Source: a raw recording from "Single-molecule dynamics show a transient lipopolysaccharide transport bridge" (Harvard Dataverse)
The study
The authors label one subunit at a time (LptA, B, C, D or E) of the machine that carries LPS from the inner to the outer membrane, and film single molecules in bacteria (inferred to be live Escherichia coli), for tracking or for spot lifetimes, untreated and under several perturbations.

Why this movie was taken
It is one of several lifetime recordings of untreated cells. Grey is LptC, the inner-membrane-anchored subunit, fluorescently labelled (tag and dye unknown). TIRF lights only the cell side next to the coverslip; cell outlines are not shown. Exposure 500 ms with dark gaps; 150 frames, unevenly spaced (mean 1.28 s, range 1.03-3.33 s), 0 to 190.9 s, the start of a 238 s recording. No stimulus during the movie. Spot-rich 30.7 µm crop, 0.080 µm per pixel after 2x enlargement, lightly smoothed, static background subtracted, fixed contrast with the brightest objects saturated; no bleach or drift correction. Spots may also vanish by bleaching, blinking or leaving the lit zone; some may be dye on the glass.

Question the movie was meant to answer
How long do individual LptC spots stay visible in place in untreated cells?

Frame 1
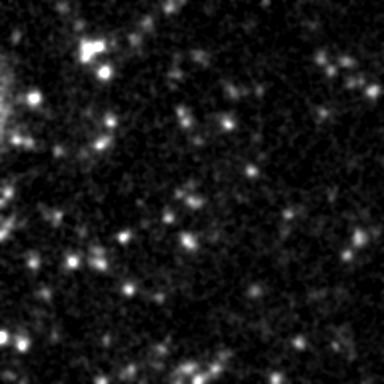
LptC is one link in the machine that moves LPS across the *E. coli* envelope. From other work, the ABC transporter LptB2FG uses ATP to extract LPS from the inner membrane, LptC receives it, and LptA carries it through the periplasm to LptD/E, which inserts it into the outer surface. LptC is anchored by a single helix that packs against the transporter, and its periplasmic domain docks LptA. An LptC joined to a complete bridge should therefore be held nearly still by the slow-moving outer membrane, whereas unbridged LptC should diffuse.

The 500 ms exposure favours held molecules, since mobile ones smear into background. Several dozen compact spots already stand out, so many labelled LptC molecules are probably confined, although one frame cannot show how long. Neighbouring spots a micron or so apart may share a cell. Elongated ones could be two molecules close together or one that moved during the exposure. The uneven brightness probably reflects copy number and depth in the TIRF field, and the saturated cluster is too bright to be a lone molecule, perhaps an aggregate or dye on the glass.

The recording asks how long each spot persists in untreated cells; bleaching will make bridges seem shorter-lived.

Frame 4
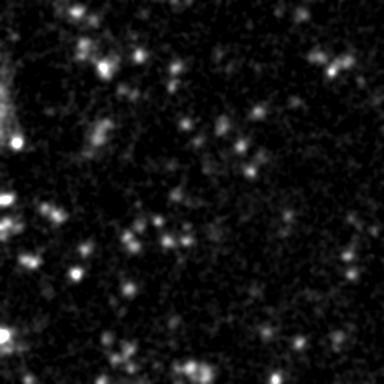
LptC appears to split into a held and a mobile population within these 4 s. Some molecules stay put: compact spots in the middle of the field and near its lower edge reappear in the same place in every exposure, as expected if LptC is docked in a transporter or complete bridge, though a few could be dye on the glass.

Many others turn over faster. Some bright spots are gone by the next exposure, about a second later, while another lasts to 3 s and is missing at 4 s. New spots also appear, which bleaching cannot explain; probably free LptC diffuses in the inner membrane and pauses, enters the lit side of the cell, or recovers from blinking. At a plausible membrane diffusion rate, an unbridged molecule could move most of a micron between frames, so neighbouring spots cannot be safely linked.

The saturated cluster breaks into dimmer, rearranging spots by 1 s, so it was probably several nearby molecules rather than a fixed aggregate or dye on glass.

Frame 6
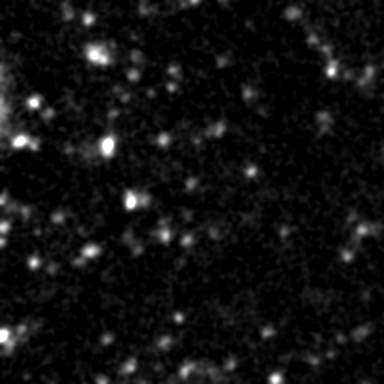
Some LptC molecules stay held while their neighbours let go or drop out of view. Near the middle, right side and lower edge of the field, several spots keep the same positions from 4 to 6 s, consistent with LptC fixed in a transporter or complete bridge. Two others hold position through 5 s, then are gone at 6 s. Such abrupt endings are what a lifetime counts, but each could be release from the complex, bleaching or blinking.

LptC may also be captured here: in the upper left, a diffuse smear about 2 µm long at 4 s gives way to a compact spot at its edge at 5 s, which stays in place and saturates by 6 s. Probably a mobile molecule slowed or docked, with the brightening from a second molecule or a position closer to the glass; a different molecule arriving is equally possible. One spot at upper right dims at 5 s and recovers in place, so a brief fading need not mean dissociation.

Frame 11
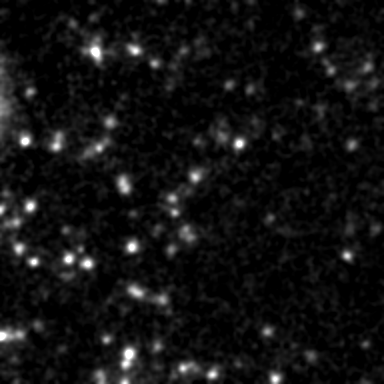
LptC now separates into stays of a few seconds and stays that outlast the interval. At least five compact spots, scattered from the left side through the lower field to the right, keep their positions in every exposure from 6 to 13 s. Their LptC is probably docked in a transporter or complete bridge, although the isolated ones could still be dye on the glass.

One molecule in the upper left shows a whole visit: it appears at 9 s, holds its place while dimming by 12 s, and is gone at 13 s. Another, left of centre, appears at 9 s and is still fixed at 13 s.

The apparent capture seen at 5 s holds only until about 8 s, then gives way to an irregular patch and faint smears in the same area. That suits release into the mobile pool better than bleaching alone, though bleaching could have exposed other mobile molecules in that cell. Such brief stays may be failed or partial assembly.

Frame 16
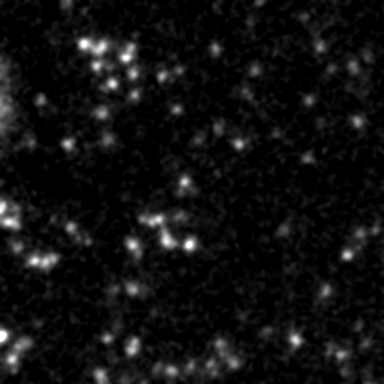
LptC keeps exchanging through a mobile pool while a minority stays anchored for at least another 6 s. At least five spots hold position in every exposure from 13 to 19 s, including one at far right and three near the lower and left edges, consistent with docking in a transporter or bridge. Another, near the lower edge, is steady until 17 s and absent from 18 s, an abrupt ending that could be release or bleaching.

Apparent continuity can mislead. The bright spot right of centre becomes a broader, displaced smear at 15-17 s, then is compact in its old place by 18 s. Mobile LptC may have crossed a dimmed held molecule, or one occupant may have replaced another.

Near the centre, a dim spot present at 15 s stays put and brightens through 19 s, probably a newly docked molecule. The upper-left group rearranges every second and shows about eight spots by 19 s, pointing to a crowded mobile population in one or more cells.

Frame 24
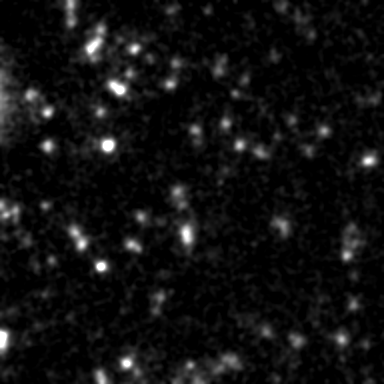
LptC keeps cycling between held and mobile states, and few stays now last the full 10 s. Three compact spots, right of centre, at the lower right and in the upper left, reappear in place in every exposure, as expected for LptC docked in a transporter or bridge. The saturated spot at the lower left edge also persists, though it could be dye on the glass. A new stop joins them: near the lower edge, a molecule appears at 22 s and keeps its site in every exposure to 29 s.

Reappearance need not mean the same held molecule. A bright spot near the lower right edge wanders about 0.5 µm over 19-22 s, is missing at 23-24 s, shows for a single exposure at 26 s and is gone again. That looks more like mobile LptC pausing or re-entering the lit zone than one fixed molecule blinking, though neither is excluded.

Left of centre, a streak about 2 µm long at 26 s leaves almost nothing at 27 s, then a fuzzy patch at 28 s and a compact, saturated spot at 29 s. Mobile LptC probably slows or docks there, but the gap means it may not be the molecule in the streak. Elsewhere on the left, groups bright at 19-20 s thin out by 29 s. Cumulative bleaching probably contributes, but new spots still appear, so exchange or entry into the lit zone continues.

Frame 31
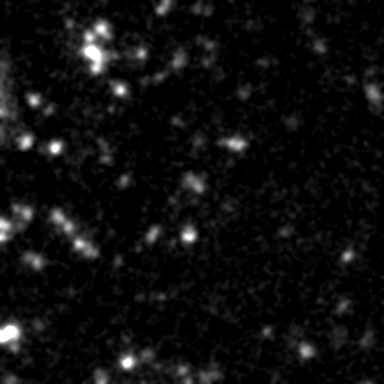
LptC still divides into long holds and brief visits. At least five spots keep their places in every exposure from 29 to 38 s: upper left, right of centre, near the centre, far right and at the lower edge. The central one dims around 33-36 s and recovers, consistent with blinking or a change in depth. At far right, diffuse signal comes and goes beside the held spot, probably mobile LptC in the same cell.

The molecule left of centre that looked captured at 29 s stays put to 33 s. At 34 s the nearest spot is dimmer and about 1 µm away, and at 37 s a bright, compact one lies about 1.2 µm from the old site before that too is lost. Movement away from the site fits this better than bleaching alone, though different molecules could have appeared. A briefer stop, below centre-left, is compact from 34 to 37 s and gone at 38 s, a visit of about four seconds.

The saturated object at the lower left edge changes shape and sheds or meets neighbouring spots, so it is probably several LptC molecules, not dye on the glass alone.

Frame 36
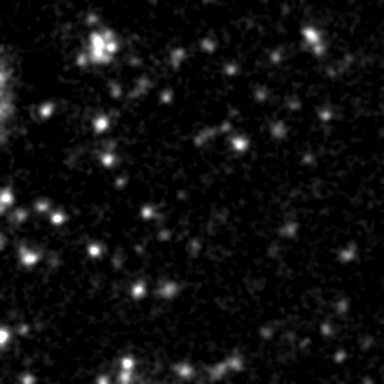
LptC is leaving its holds in more than one way, while a few sites outlast the interval. The spots right of centre, at far right and at the lower edge reoccupy their places throughout, although the first dims at 40-41 s and recovers, as before. The central spot instead loosens into an elongated patch at 40 s and scattered dim signal by 41 s, better explained by release into the inner membrane than by bleaching. A compact spot on the left simply vanishes between 40 and 41 s; that ending could be either.

New stops form too. On the left, a chain of spots gives way by 40 s to one site that fades at 41 s, saturates at 44 s and then dims, perhaps as a second molecule briefly joined. At upper right, a compact spot at 41 s becomes a streak about 4 µm long at 42 s, then partly condenses again by 45 s: probably mobile LptC ranging along a cell between pauses.

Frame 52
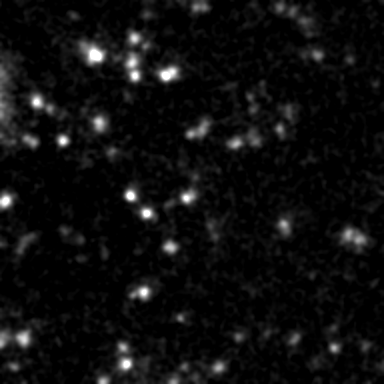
LptC's long holds are thinning out to a few. Two spots occupy the same place throughout these 20 s, one left of centre and one near the lower edge. That is the behaviour expected of LptC locked into a complete bridge, although it could also be docked in the transporter alone. The lower-edge molecule stays put while a neighbour disappears from one side and another appears on the other, so mobile LptC probably passes close by without displacing it.

Two older stays end here, each after more than 40 s. The far-right molecule, in place in every exposure since 0 s, is last there at 49 s and gives way to shifting patches. The molecule right of centre, in place since 9 s, spreads at 49 s, is compact at 51 s, dims at its site by 55 s and is absent at 56 s. A bright spot returns within 0.2 µm for one exposure at 58 s, then dim ones lie nearby at 65 s; a blink of the same molecule and new arrivals would look alike.

At upper left, LptC disperses, lines up and regathers every few seconds, so bleaching has not exhausted the mobile pool. The lower-left edge object fades by 52-55 s and flares again at 56-58 s with a changed shape, further weakening the glass-dye reading.

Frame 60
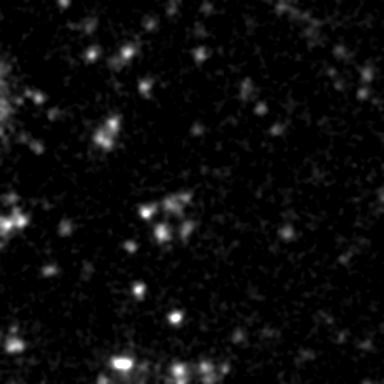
LptC's longest holds are now surrounded by molecules that keep moving. The spot left of centre stays in place throughout, consistent with docking in a complete bridge or the transporter alone. Its upper neighbour dims and is gone by 72 s, while a chain on its other side shifts and blurs into a patch by 76 s. Anchoring is therefore a property of single molecules, not of the whole region. The lower-edge hold also lasts, but other molecules overlap it from about 66 s and leave a merged doublet at 75-76 s, so its own ending would now be harder to time.

Some vacant sites refill. On the left, a spot bright at 67 s is gone at 69 s; three spots gather about 1–2 µm away by 74 s, probably mobile LptC re-entering view. Below centre, one site fades by 70-72 s and is bright again at 74–76 s, from blinking or a new arrival. The right-of-centre site does not: its last dim spot is lost at 69 s and nothing rises above background there through 76 s, so the long stay at that site has probably ended, by release or bleaching.

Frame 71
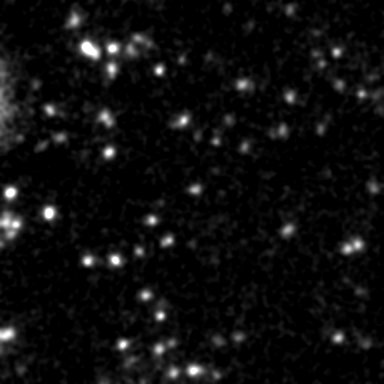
One of LptC's longest holds ends here, so even a molecule fixed for over a minute does not stay visible indefinitely. The lower-edge spot, at one site since 22 s, is there in every exposure to 89 s and gone at 90 s, a stay of about 67 s, while a neighbour about 1.5 µm away, present since 85 s, remains. Either release or bleaching could explain so abrupt a loss. The left-of-centre hold, at its site since 45 s, lasts until 85 s; a brighter spot sits about 0.7 µm away at 86 s and another at a similar distance at 90 s, from slow movement or, perhaps more likely, different molecules.

On the left, the three clustered spots condense into one saturated spot at 77 s, loosen by 79 s and thin to almost nothing by 84 s, then changing pairs return, probably LptC diffusing within one cell. Right of centre, the site stays dark to 86 s and holds a dim spot again at 87-90 s. After so many dark exposures a new arrival is as plausible as a blinking or depth-shifting held molecule.

More compact spots at 90 s show that bleaching has not exhausted the pool, though sharpening across separate cells may partly reflect focus.

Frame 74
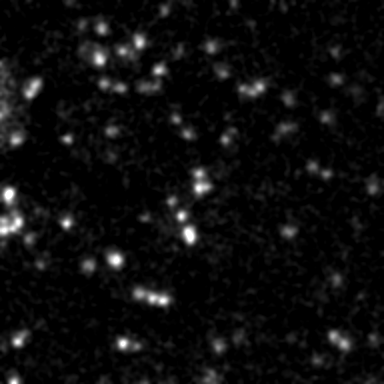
LptC keeps flipping between held and mobile states, and only a few sites outlast even these 4 s. Compact spots in the upper left, below centre-left and near the lower edge keep their positions in every exposure, consistent with docking in a transporter or complete bridge. A fainter site right of centre nearly fades at 92 s and returns in place, again more like blinking or a depth change than release.

At lower right, LptC is lost in steps: a doublet becomes one spot at 91 s, dims at 92 s and is gone by 94 s. Each step could be release or bleaching. On the left, a compact spot blurs at 91 s, a saturated one sits about 0.5 µm away at 92 s, and little remains at 94 s, probably mobile LptC pausing for about a second.

Below centre, one spot at 92 s becomes a row of three about 2–3 µm long at 94 s, probably LptC along one cell. The mobile pool is still not exhausted.

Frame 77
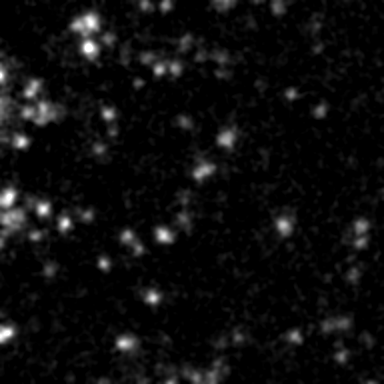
LptC leaves view here in groups as well as singly. The row below centre is missing at 95 s, with one spot back at its middle by 97 s, and a similar row at upper right also disappears within that second. Simultaneous bleaching of several molecules is unlikely; more likely mobile LptC dispersed or left the lit zone, or each row was fewer molecules smeared by motion during one exposure.

Held molecules nearby outlast this. Compact spots on the left, above centre-left and near the lower edge keep their sites from 94 to 97 s, as expected of docked LptC. A neighbour joins the lower-edge spot at 95–96 s and is not resolved at 97 s, so this is probably a passing molecule that did not displace it.

Near the centre, one bright spot is gone by 96 s. About 2 µm away, another appears at 95 s, dims, then brightens at 97 s, slightly displaced; re-docking or a new arrival would look alike.

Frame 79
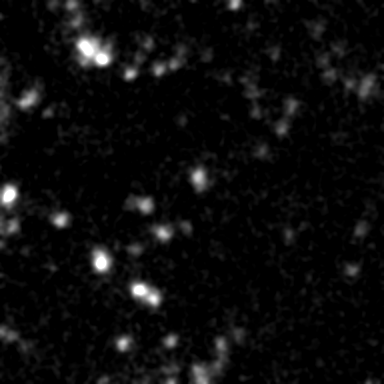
LptC's short stops end here within about a second of forming, while a few holds persist. Left of centre, a faint spot at 97 s is joined or replaced by two bright, compact ones about 1.9 µm apart at 99 s, and both are gone by 100 s. Losing neighbours together suits mobile LptC moving on or leaving the lit zone better than independent bleaching; the 100 s exposure is softer everywhere, so some fainter losses are only focus, but these two were bright. Farther left, a clustered patch likewise disperses by 99 s.

In the lower left, two spots keep their sites throughout, consistent with LptC docked in a transporter or bridge. One brightens at 99 s, then has a brighter neighbour about 1 µm away at 100 s. The dimmer of the pair sits within about 0.1 µm of the old site, so it was the held one, and a second, probably mobile LptC stopped beside it.

Near the centre, one site empties at 99 s and refills at 100 s, leaving blinking or exchange unresolved. At upper left, two saturated spots condense by 100 s from looser signal, so the mobile pool still supplies new pauses.

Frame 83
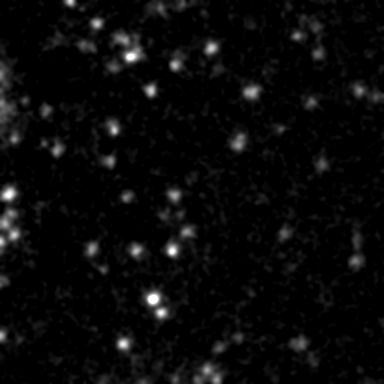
LptC mostly exchanges over these 5 s, and three sites stay occupied throughout. Spots at the left edge and near the lower left hold position, as does one member of the doublet below centre-left, consistent with LptC docked in a transporter or complete bridge. That doublet is now clearer: the brighter newcomer of 100 s is no longer resolved by 104 s, and another molecule appears on the opposite side at 105 s. The dimmer partner stays put, so mobile LptC probably passed it without displacing it.

The saturated upper-left pair disperses by 101 s, so those stops were brief. The nearby bright spot left of centre weakens and shifts by 102 s; the one at 104 s lies over 1 µm away, probably a moved or different molecule.

On the left, an area almost empty at 100 s fills with short-lived, rearranging spots, so mobile LptC probably still enters the lit zone. Spots sharpen together from 102 s, so focus may explain some brightness changes.

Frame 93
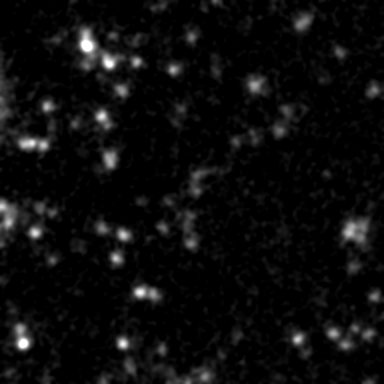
LptC now leaves only one clear long hold, while other molecules regroup within their cells. The lower-left molecule keeps its exact site in every exposure from 105 to 118 s, as expected of LptC docked in a complete bridge or transporter. It arrived only at about 86 s, so it was not dye on the glass from the start, though dye landing later is not excluded. The left-edge hold, in place since about 90 s, is still compact at 114 s but has dropped to little more than background at 115 s. This could be release, bleaching or blinking, but it does not recover by 118 s, giving a stay of about 25 s.

The doublet below centre-left now loosens. Its steady member leaves its site after 105 s; the signal becomes a single spot at 111 s, a dim chain at 115 s and a differently oriented pair at 118 s, so LptC there probably diffuses within one cell between pauses.

On the left, a row at 111 s is lost by 114 s, and a shorter one occupies the same area at 118 s. At upper left, scattered spots give way to a bright arc about 4 µm long at 115 s. Mobile LptC probably revisits these cells' lit membrane, so bleaching has not exhausted it.

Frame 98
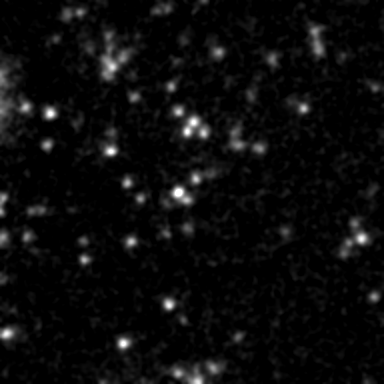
LptC adds new stops while its longest hold continues. The lower-left molecule keeps its exact site through 124 s, and a second LptC lies about 1 µm away at 120 s and has moved or vanished by 122 s. Mobile LptC so close makes dye on the glass less likely, though not excluded. A dimmer molecule at the right edge also stays put throughout, and new ones right of centre and below centre-left hold from 120 to 124 s, probably freshly docked.

Left of centre, one hold ends differently: fixed through 122 s, it dims and elongates at 123 s and is gone at 124 s, which suits release better than bleaching. The lower-right group and the doublet below centre-left instead vanish together by 119 s, pointing to dispersal or leaving the lit zone, although that exposure is blurred overall.

At upper left, LptC lines up at 120 s, crowds at 122 s and disperses by 124 s, as a mobile pool in one or more cells would.

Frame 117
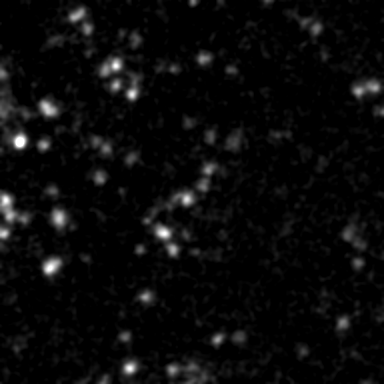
LptC completes two long visits here. The molecule right of centre, fixed since 120 s, occupies the same site in every exposure through 146 s and is gone by 148 s: a stay of about 26 s, dimmed at times and recovered, which fits docking in a transporter or complete bridge, although release and bleaching remain alternatives for its ending. The lower-left hold also ends, in place to 131 s and gone by 132 s, about 45 s after it appeared. A dim spot returns to its site only once, at 136 s, so a blink or a passing molecule is possible. As that hold ends another begins: near the lower edge, just right of centre, a molecule appears by 132 s and keeps its site in every exposure to 149 s.

Near the centre, a cluster of four spots thins to two at 128 s and one at 132 s. That last site stays occupied, and partners reappear beside it, until 141 s; LptC probably docks there while neighbours diffuse past.

At upper left, LptC lines up at 141 s, nearly disappears at 145 s and regroups at 149 s, when new bright spots also appear on the left. The mobile pool evidently persists, though a general dimming at 145 s may partly be focus.

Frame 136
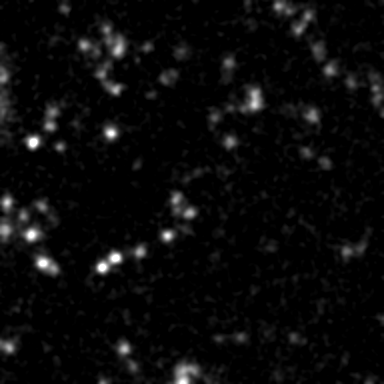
LptC turns over at most sites, and one long stay gives way to new ones. Near the lower edge, just right of centre, the molecule held since 132 s is last in place at 153 s, a visit of about 21 s that ends within one exposure. At lower left, another molecule appears at 158 s and occupies the same site in every exposure to 173 s, as expected of LptC docked in a transporter or complete bridge. Below centre-left, a third stops by 167 s and is still in place at 173 s, with a second about 1.4 µm away: probably mobile LptC arriving without displacing it.

Other apparent persistence is looser. The saturated spot at left shifts about 0.7 µm by 152 s, fades by 161 s, and a bright one returns nearby at 169 s but shifts again by 173 s. Near the centre, a spot recurs from 152 to 169 s, but positions differ by up to 0.7 µm, suggesting confined movement or exchange rather than one lifetime.

At upper left, LptC rows and clusters keep rearranging. At upper right, sparse signal at 169 s becomes a chain by 173 s, probably spanning several cells. The mobile pool persists despite bleaching, though the dimmer field at 165 s may reflect focus.

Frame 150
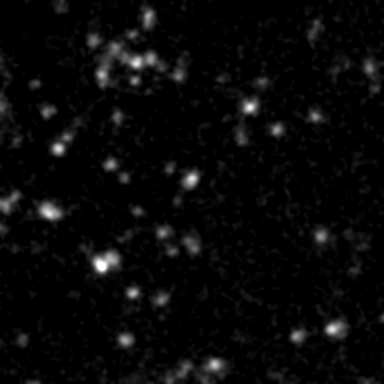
One LptC stays fixed while its surroundings turn over almost completely. Below centre-left, one member of the 173 s pair keeps its site in every exposure to 191 s. In place since about 167 s, it has stayed at least 24 s and has not ended, as expected of docking in a transporter or complete bridge. Its partner is already gone at 174 s, and at 191 s another molecule lies about 1 µm away on the same side, so mobile LptC again probably passes without displacing it.

A second site just below stays occupied in every exposure from 177 to 191 s within about 0.4 µm, so slow movement or exchange is possible. The lower-left molecule instead holds its exact site to 183 s, is missing at 184-186 s, shows dimly once more in place at 187 s and is gone from 188 s. That brief return could be a blink, which would lengthen a stay of about 25 s. The spot at 191 s lies about 0.7 µm off, perhaps a new arrival.

At upper left, LptC crowds, brightens and spreads again. After three minutes a mobile pool remains, and visible stays range from about a second to more than a minute; bleaching makes the long ones minimum estimates.

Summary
LptC, anchored in the inner membrane, receives LPS extracted by LptB2FG and passes it to the LptA bridge (known from other work). LptC docked in a transporter or bridge should stay almost still, while free LptC should diffuse. The movie fits this two-state picture, though spots alone cannot show what holds a molecule.

Within the first 4 s, some spots kept their places while others vanished, appeared or blurred within about a second. Apparent docking occurred at 5 s and 29 s, when smears gave way to compact spots; both stops lasted only seconds. A few sites lasted far longer: far right (0-49 s), right of centre (9-55 s), lower edge (22-89 s), left of centre (45-85 s), lower left (86-131 s), right of centre again (120-146 s), and below centre-left (167 to at least 191 s). Most of these endings took one exposure. Around them molecules kept regrouping, most densely at upper left. Detected spots fell from about 45 to 30 per frame and total signal halved, so bleaching reduced the labelled pool without exhausting it. With no stimulus, this looks like steady exchange rather than a response.

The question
Partly answered. Most LptC spots do not stay: about four in five are found at a site for a single exposure. Counting spots that reappear within about 0.25 µm in consecutive exposures, 61 stays last at least 5 exposures (about 5 s), 21 at least 10 (about 12 s) and 7 at least 20 (about 24 s); the longest lasts 53 exposures, about 67 s. With the frames shuffled in time, only one run reaches 5 and none reaches 8, so the long stays are real. They hold about an eighth of all spot sightings.

These are visible times, not binding times. Among stays that reach 8 exposures, the mean further survival is about 10 exposures (13 s). An untreated LptC movie filmed every 0.5 s gives about 8 exposures (4 s). Similar survival in exposures but not in seconds is what bleaching would produce, although that movie comes from another day and its light dose is unknown. Long stays are therefore minimum estimates. Blinking and soft-focus frames shorten apparent stays, replacement at one site lengthens them, and stops under a second are largely missed. A lifetime needs the same tracking at several dark intervals to separate bleaching from release.

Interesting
1. *Held LptC tolerates close neighbours.* Second molecules came and went about 1 µm away (97-105 s, 120–122 s, 173–191 s). Mobile LptC may not readily displace docked LptC. Confidence is low to moderate, because contact was not resolved. Two-colour tracking, with extra unlabelled LptC expressed, would test displacement.

2. *Refilled sites need not be lasting docking points.* Ended holds were reoccupied in about 6-7% of later exposures, no more than places where a spot had been seen only once (about 6%), so crowding in the cells could explain it. Still, three long holds (22-89, 86-131 and 158-187 s) lay within 1.6 µm of each other at lower left. That could be chance, one well-lit cell, or a favoured patch of envelope. Co-imaging LptC with LptB2FG or LptD and cell outlines would tell.

3. *LptC crowds persistently at upper left.* Rows, clusters and arcs kept re-forming there from 0 to 191 s while single spots turned over, with about twice the spot density of the field average. It could mean cells with more label, several packed cells, or LptC-rich membrane regions. I am confident it recurs, not why. Cell outlines, a membrane stain and density maps per cell would tell.

